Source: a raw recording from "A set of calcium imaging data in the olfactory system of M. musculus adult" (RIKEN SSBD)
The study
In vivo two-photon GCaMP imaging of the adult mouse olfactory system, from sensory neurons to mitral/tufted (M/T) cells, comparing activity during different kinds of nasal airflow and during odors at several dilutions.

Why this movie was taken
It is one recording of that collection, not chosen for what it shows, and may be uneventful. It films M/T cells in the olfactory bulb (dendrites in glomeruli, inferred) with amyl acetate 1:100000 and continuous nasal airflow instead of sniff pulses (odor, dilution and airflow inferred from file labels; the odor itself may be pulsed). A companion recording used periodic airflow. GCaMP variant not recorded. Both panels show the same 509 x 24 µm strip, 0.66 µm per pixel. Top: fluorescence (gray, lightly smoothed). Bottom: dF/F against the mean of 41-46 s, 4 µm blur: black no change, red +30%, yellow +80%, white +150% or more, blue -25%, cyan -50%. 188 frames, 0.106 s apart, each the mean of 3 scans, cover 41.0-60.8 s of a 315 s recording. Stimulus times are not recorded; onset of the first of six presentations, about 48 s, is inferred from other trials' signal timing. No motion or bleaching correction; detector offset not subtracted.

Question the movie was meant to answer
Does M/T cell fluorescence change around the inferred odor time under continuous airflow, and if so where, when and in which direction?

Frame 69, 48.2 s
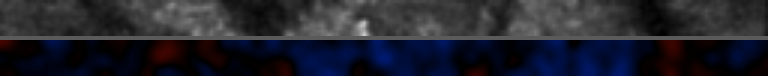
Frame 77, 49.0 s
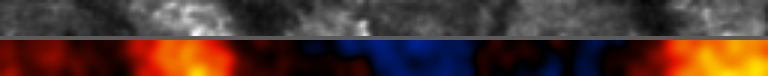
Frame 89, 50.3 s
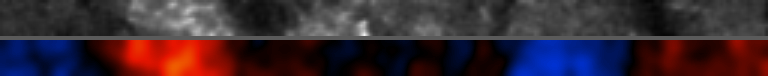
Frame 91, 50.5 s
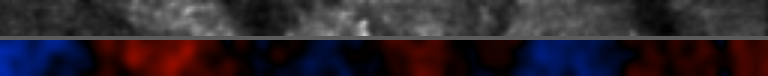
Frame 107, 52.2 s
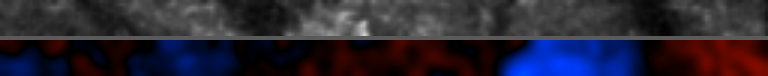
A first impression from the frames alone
Airflow pattern may decide whether a glomerulus joins the odor response. Seen in frames: while the two responsive tufts exceed 100%, the broad territory stays within about 12% of its mean, rising only about 10% with each wave. My earlier comparison found 50-60% rises there in each wave under periodic flow, at the same dilution. Established: many sensory neurons respond to pressure as well as odor. Inference: this glomerulus may need pressure pulses plus odor to cross threshold, or steady flow may adapt its input or keep it inhibited. The odor map would then depend on the sampling pattern, not just chemistry. One presentation of each condition cannot exclude state, focus or delivered-dose differences.

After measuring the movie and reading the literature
Odor response missing in one glomerulus under steady airflow
In one mouse, 1 of 6 bulb territories brightened to an odor during sniff-like air pulses but showed almost no extra signal during steady airflow; with one presentation of each, a weaker odor dose or a change of state could explain it.

The decisive tests could not be run: later presentations, odorless airflow trials, measured odor dose and sensory-axon recordings are absent. What follows rests on one presentation per condition in one field.

The olfactory bulb receives two signals with each sniff, odor and the pressure of the moving air. These files compare mitral/tufted dendrites under sniff-like pulses and under steady flow, in the same field (r = 0.93).

Of 6 territories, 2 tufts rise with odor in both files and 1 falls in both. The broad territory rises only under periodic flow: mean +48%, peaks +101% and +84%, against +2% under continuous flow with bumps of 11% and 20%. The difference exceeds every pairing of quiet windows, in percentage and in brightness, and an injected response of the same size would always have been detected. Motion, clipping and bleed do not explain it. The observation stands. It is a loss of most of the response, not clearly all, because the small bumps follow the tuft waveform even after bleed subtraction (r = 0.77, null maximum 0.73).

Several measurements weaken the proposed meaning. The far-left territory goes the opposite way, rising under continuous flow only, although its difference between files is within chance. A second territory, equally locked to airflow, gains only 7% with periodic odor and 10% with continuous odor, so airflow locking does not predict recruitment. The broad territory's odor waves lead the airflow rhythm by about 65 ms, but the tufts, which need no pulses, lead by more. Nor is the broad territory silent under steady flow: spontaneous events reach 0.353, the brightness of its periodic odor peak. A simple failure to reach threshold from rest is therefore wrong.

Delivery may differ too. All three territories that respond under periodic flow have lower dF/F under continuous flow (0.66, 0.85, 0.05), and the tufts rise 50-84 ms later, less than a frame. Strongly driven tufts could hide a dose loss that a near-threshold glomerulus would show. Against this, the right tuft is not reduced in brightness (1.09), and its dF/F partly reflects a changed baseline. I rank weaker or slower delivery first (50%), then state (25%), pressure facilitation (20%) and artefact (5%). The cause remains untested.

Two odor waves appear under 'continuous' flow, so steady odor delivery is not shown.

The likely source, Iwata et al. 2017, was unavailable; it is cited for loss of odor phase shifts without mechanical input. The nearest opened paper, in rats, found that sampling frequency had little effect on the activation map. I found no report of one glomerulus gated by airflow pattern, but with the source unread that says little.

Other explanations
1. Pressure pulses facilitate the odor response in this glomerulus: about 20%. For: it is airflow-locked under periodic flow (77-80% of power at 1.5-1.85 Hz, 13% or less under continuous flow). Against: 'mid bright' is as airflow-locked (amplitude 0.26 versus 0.24) but is not recruited: rhythm-corrected odor change +7% periodic (above its null maximum of 4%) and +10% continuous (at its null maximum). The odor waves lead the airflow rhythm by 63-69 ms, but the two tufts, which respond under both flows, lead it by more (92-120 ms), so the lead is no evidence for gating. Airflow-only and dose-matched trials are needed and absent.
2. State, baseline or ongoing activity, including inhibition coinciding with the odor: about 25%. For: under continuous flow the territory has irregular events as bright as its periodic odor peak (0.353 in both), and its floor is higher (10th percentile 0.188 versus 0.130); baseline brightness differs 1.40-fold. Against: mean odor-window brightness above the floor still differs twofold (0.061 versus 0.130), and no quiet-window pairing reaches the difference.
3. Artefact: about 5%. Wrong field, clipping, motion, bleed and the dF/F denominator are each excluded or too small.
Input adaptation or sustained inhibition under steady flow cannot be separated from 1 and 2.

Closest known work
Nearest opened: PMC3398873 (passages), rat voltage-sensitive dye imaging with artificial sniffing from 0 Hz (continuous) to 10 Hz. Continuous flow evoked only a tonic response; sampling frequency had little effect on the activation map. Same: continuous versus pulsed sampling in glomeruli. Differs: rat, lower resolution, and a largely stable map, opposite to the reader's claim.
PMC3027679 (passages): rat M/T units; changing nasal flow rate alters the odor-response pattern in 50-58% of units; continuous flow gives no respiratory rhythm. Differs: units and flow rate, not glomerular recruitment.
PMC12506969 (passages): mice learn subthreshold odor-plus-airflow stimuli faster than either alone. Same idea of summation; differs: behaviour.
PMC13116878 (passages): glomerulus-specific basal activity depends on airflow; no odor by airflow-pattern comparison.
PMC6597857 (passages): mouse M/T imaging, artificial inhalation; clean-air responses rare; no steady-flow arm in the passages read.
Not opened: Iwata et al. 2017 (no PMC id; probably the same data) and PMC6596515 (Wu et al. 2017).
What is left as new: one mouse territory whose odor response was almost absent in the steady-flow recording, cause untested.

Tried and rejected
Field mismatch: rejected by registration. Motion or repeated frames: rejected. Bleed from the tufts: the gap beside the left tuft gains only 0.016-0.018 in both files, versus 0.084. dF/F denominator: difference persists in brightness and for scale factors of 1.0-1.4. Airflow rhythm alone: +45% remains. Missed response of equal size: rejected by injection. Phase lead as evidence for gating: rejected, the tufts lead more. Silent territory under steady flow: rejected, spontaneous events are large. Uniform dose loss: neither shown nor excluded. Could processing produce it? Averaging 3 scans and a 4 µm blur act alike on both files and cannot remove a response lasting about 1 s from one territory. The 5 s baseline changes percentages but not the brightness difference. The 24 µm strip could sample part of a glomerulus, though the field matches. The excerpt of one presentation in six could well make a chance failure look like a rule.

